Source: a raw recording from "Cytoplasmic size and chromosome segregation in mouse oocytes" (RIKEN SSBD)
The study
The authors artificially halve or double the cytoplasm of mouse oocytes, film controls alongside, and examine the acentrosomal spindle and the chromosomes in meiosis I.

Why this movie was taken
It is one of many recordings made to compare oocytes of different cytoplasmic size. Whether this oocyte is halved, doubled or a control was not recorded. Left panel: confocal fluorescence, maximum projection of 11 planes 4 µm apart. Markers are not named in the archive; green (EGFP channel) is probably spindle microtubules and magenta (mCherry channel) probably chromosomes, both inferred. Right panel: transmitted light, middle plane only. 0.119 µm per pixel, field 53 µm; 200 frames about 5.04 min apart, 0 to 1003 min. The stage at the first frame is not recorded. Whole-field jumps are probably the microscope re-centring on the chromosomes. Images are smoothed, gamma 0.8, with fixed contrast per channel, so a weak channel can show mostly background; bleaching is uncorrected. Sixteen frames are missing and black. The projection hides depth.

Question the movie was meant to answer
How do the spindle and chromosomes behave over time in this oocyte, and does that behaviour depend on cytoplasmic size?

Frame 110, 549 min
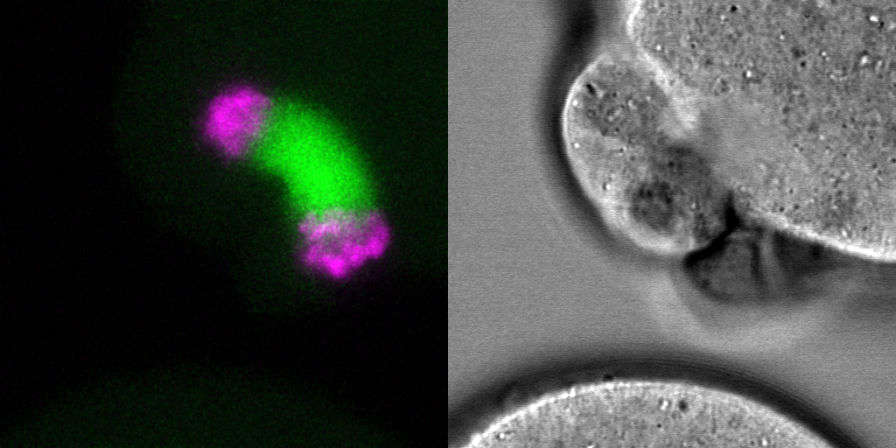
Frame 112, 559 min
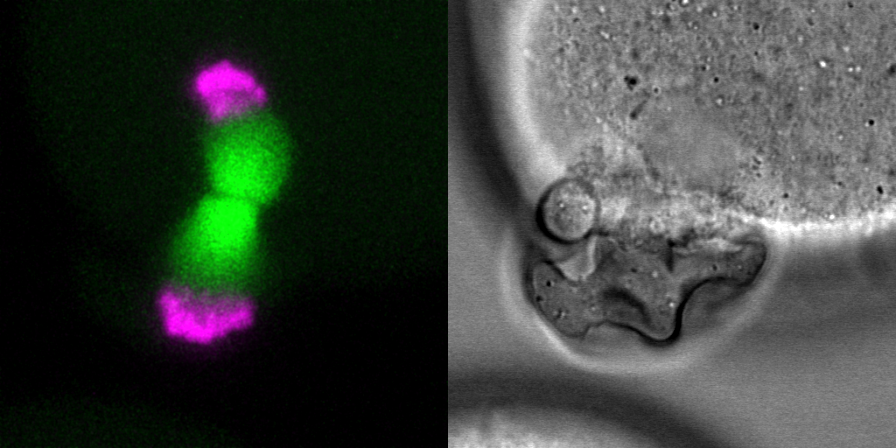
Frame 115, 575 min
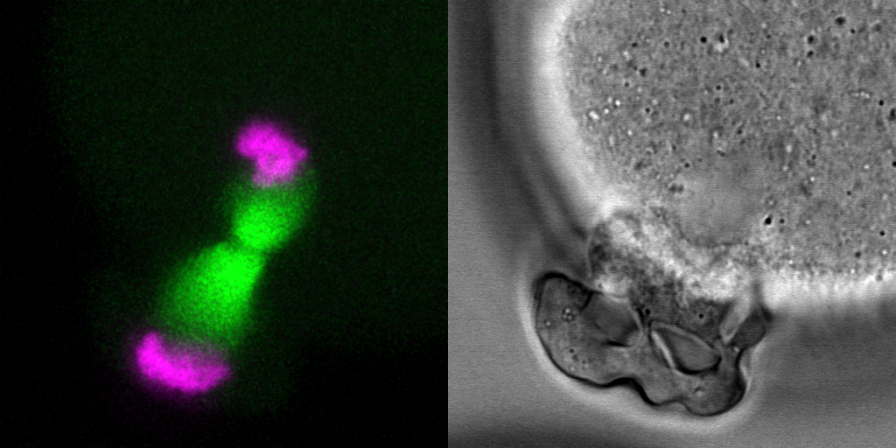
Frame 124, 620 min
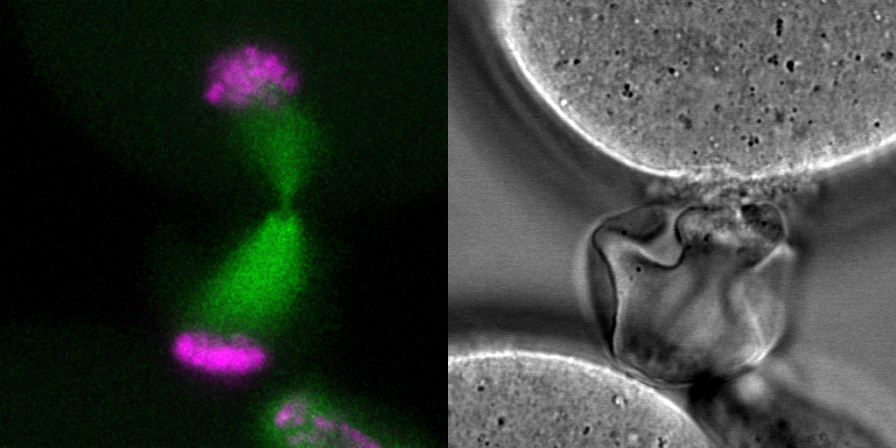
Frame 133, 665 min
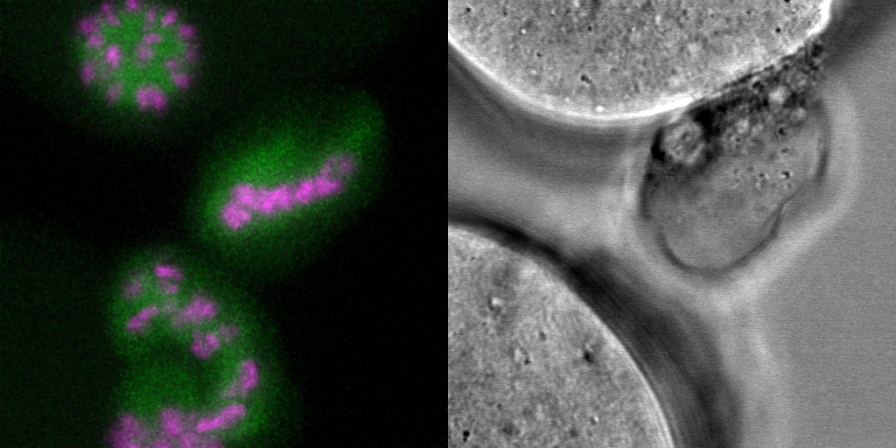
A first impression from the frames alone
The oocyte-side half of the telophase spindle disassembles before the polar-body half. Seen: from 559 to 620 min the oocyte-side half becomes thinner and dimmer, while the polar-body half stays a broad bright wedge. A bias toward the former midzone side remains in the polar body at 655-665 min. Inference: the daughters share a narrowing bridge but may already differ in microtubule-destabilising activity, Cdk1 recovery or the size of the soluble pool. The large volume difference is a natural candidate and fits the theme of the study. Tilt could affect one half, but the asymmetry lasts through changes in the axis.

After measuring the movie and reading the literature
Egg-side half of dividing spindle fades first
As a mouse egg pinched off its first polar body, the projected signal of the spindle half left in the egg faded before the half in the polar body; this was seen in two of four filmed eggs, in the other two the halves faded roughly together, and the cause is untested.

The tests that would settle the cause could not be run: there are no z-stacks, kinase reporters or equalised daughters. The one check of the size idea came out against it.

In the main movie the spindle half left in the oocyte does fade first. From 559 to about 585 min both halves are equally bright, the oocyte half being mainly shorter and thinner. It then falls to 0.63 of its starting signal at 595 min and 0.33 at 620, while the polar-body half is still 0.95 at 610 and 0.82 at 620. The ratio climbs from about 1.3 to 3, and the rise survives changes of threshold, neck position and window length.

Could the projection have made this? In part. Clipping in the polar body can hide early loss there. Chromosome edges at the oocyte end become blurrier at 610-620 min, and some polar-body chromosome pixels are clipped, so the focus control is imperfect. But at 595-605 min sharpness is balanced (1.02-1.04) and chromosome signal nearly so (1.03-1.14), while the green ratio is already 2.0-2.2. A real difference in loss is therefore the best reading for this oocyte, at about 75%; 3D content remains unmeasured.

The event is seen in 2 of 4 oocytes. L37 shows a larger change, but its oocyte half also shortens and its control is more clipped, so its 8.8 is inflated. L18 keeps a nearly fixed inequality, with a weak trend. L6 shows no integrated asymmetry after the first frame, although its polar-body half is brighter by one late measure. Sharpness also follows the sign of the asymmetry across movies, a warning that viewing geometry contributes.

The mechanism is untested. Asymmetry does not increase with rough oocyte diameter, though four unlabelled cells cannot exclude a volume effect. Earlier advance of the oocyte towards meiosis II fits three of four: oocyte chromosomes spread first in L34 and L37, and have no lead in L6. L18 spreads oocyte-first without progressive asymmetry, and the fade precedes the spreading by tens of minutes, so this is inference.

The nearest opened paper, PMC10654508, already shows that oocyte-side and polar-body-side microtubules differ in telophase I and that forced symmetric division removes the difference. Its EB3 data point the other way, with more microtubules on the egg side. What is left as new is only the timed order of fading. The source abstract does not mention it; the paper was not found. Next: 3D tubulin in both halves from the original stacks, sorted by treatment.

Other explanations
1. Depth, tilt or defocus in the projection. For: edge sharpness PB/O follows the asymmetry across movies (L37 mostly 1.1-1.4, L34 rising to 1.42, L18 about 1.0-1.2, L6 0.66-0.88). In L37 up to 27% of PB against at most 14% of oocyte chromosome pixels are clipped, its chromosome ratio rises 0.92 to 1.27, and its oocyte half shortens from 13-16 to about 9 µm; in 8 µm windows its ratio goes only 1.3 to 2.0. Against, in L34: at 595-605 min sharpness is 1.02-1.04 and chromosome ratio 1.03-1.14 while green is 2.0-2.2, and the oocyte half does not shorten. About 15% for L34; a substantial contributor in L37.

2. Unequal partition only. For: L18 keeps about 1.4-1.6. Against in L34: the ratio rises in equal windows and relative to each half's own start. About 10%.

3. Large volume destabilising microtubules. Against: projected circle-fit diameters are about 48-55 µm (L37), 56-62 (L18), 62-69 (L34), 59-77 (L6, drifting), with final ratios 8.8, 1.6, 3.0, 1.0. Asymmetry does not rise with size, but n = 4, fits are rough and PB volume is unmeasured. About 12%.

4. Mechanics: the L34 polar body is folded and blebbing at 559-600 min and L6's is flattened. Untested, about 15%.

5. Tubulin recycled into the new oocyte spindle: it appears as the old half vanishes, but the decline begins 30 min or more earlier. A contributor at most.

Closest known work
Nearest: PMC10654508 (opened; meiotic midbody cap, mouse). Same: in early telophase I, oocyte-side microtubules end in a ball and PB-side ones in a socket, and the difference is lost when division is forced symmetric. Differs: midzone shape, MKLP1 cap and translation; no timing of loss in each half in the passages read. It found EB3-labelled microtubules more abundant on the egg side, opposite in direction to our late signal; stage and marker may explain this. Left as new: only the measured order of fading, in 2 of 4 events.

PMC6168559 (opened): live MI anaphase; furrowing at the protrusion base, midway along the spindle. Not loss per half; our off-centre neck is within placement error, so no conflict is claimed.
PMC7341875 (opened): midzone speed and furrow timing; no disassembly order in the passages read.
PMC7253481 (opened; Kitajima laboratory, EGFP-Map4 and H2B-mCherry): consistent with the inferred markers, notes rapid MII spindle reformation; no half-spindle comparison in the passages read.
PMC3179692 (opened): polar body mechanics in MII eggs; not half-spindle loss in the passages read.

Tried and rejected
Straight-chord splitting failed on curved spindles and mistook a neighbour for the PB (frames 126-128). An automatic neck finder put the neck beside the chromosomes in three movies. Ratios from both are discarded; the a check chromosome areas do not depend on the neck. Hand-placed necks with traced midlines were overlaid and looked right in L34, L6 and L18; the L37 overlay of that version was not displayed. Necks were read from thumbnails by one unblinded observer, error about 1 µm; a 1.5 µm shift was tested. The method gave about 1.0 in L6 and 8.8 in L37, so it can report absence and presence. L6 was followed for only 35 min from first neck because its halves vanished sooner. L6 is not symmetric by every measure: late 75th-percentile brightness is 1.31-1.75 in favour of the PB (585-595 min), while 8 µm windows drift to 0.91. L18's last frames also favour the PB by that percentile (1.17-1.24). A check failed on a missing module. The chromosome clipping and sharpness check was added after the first draft and weakened the focus argument.

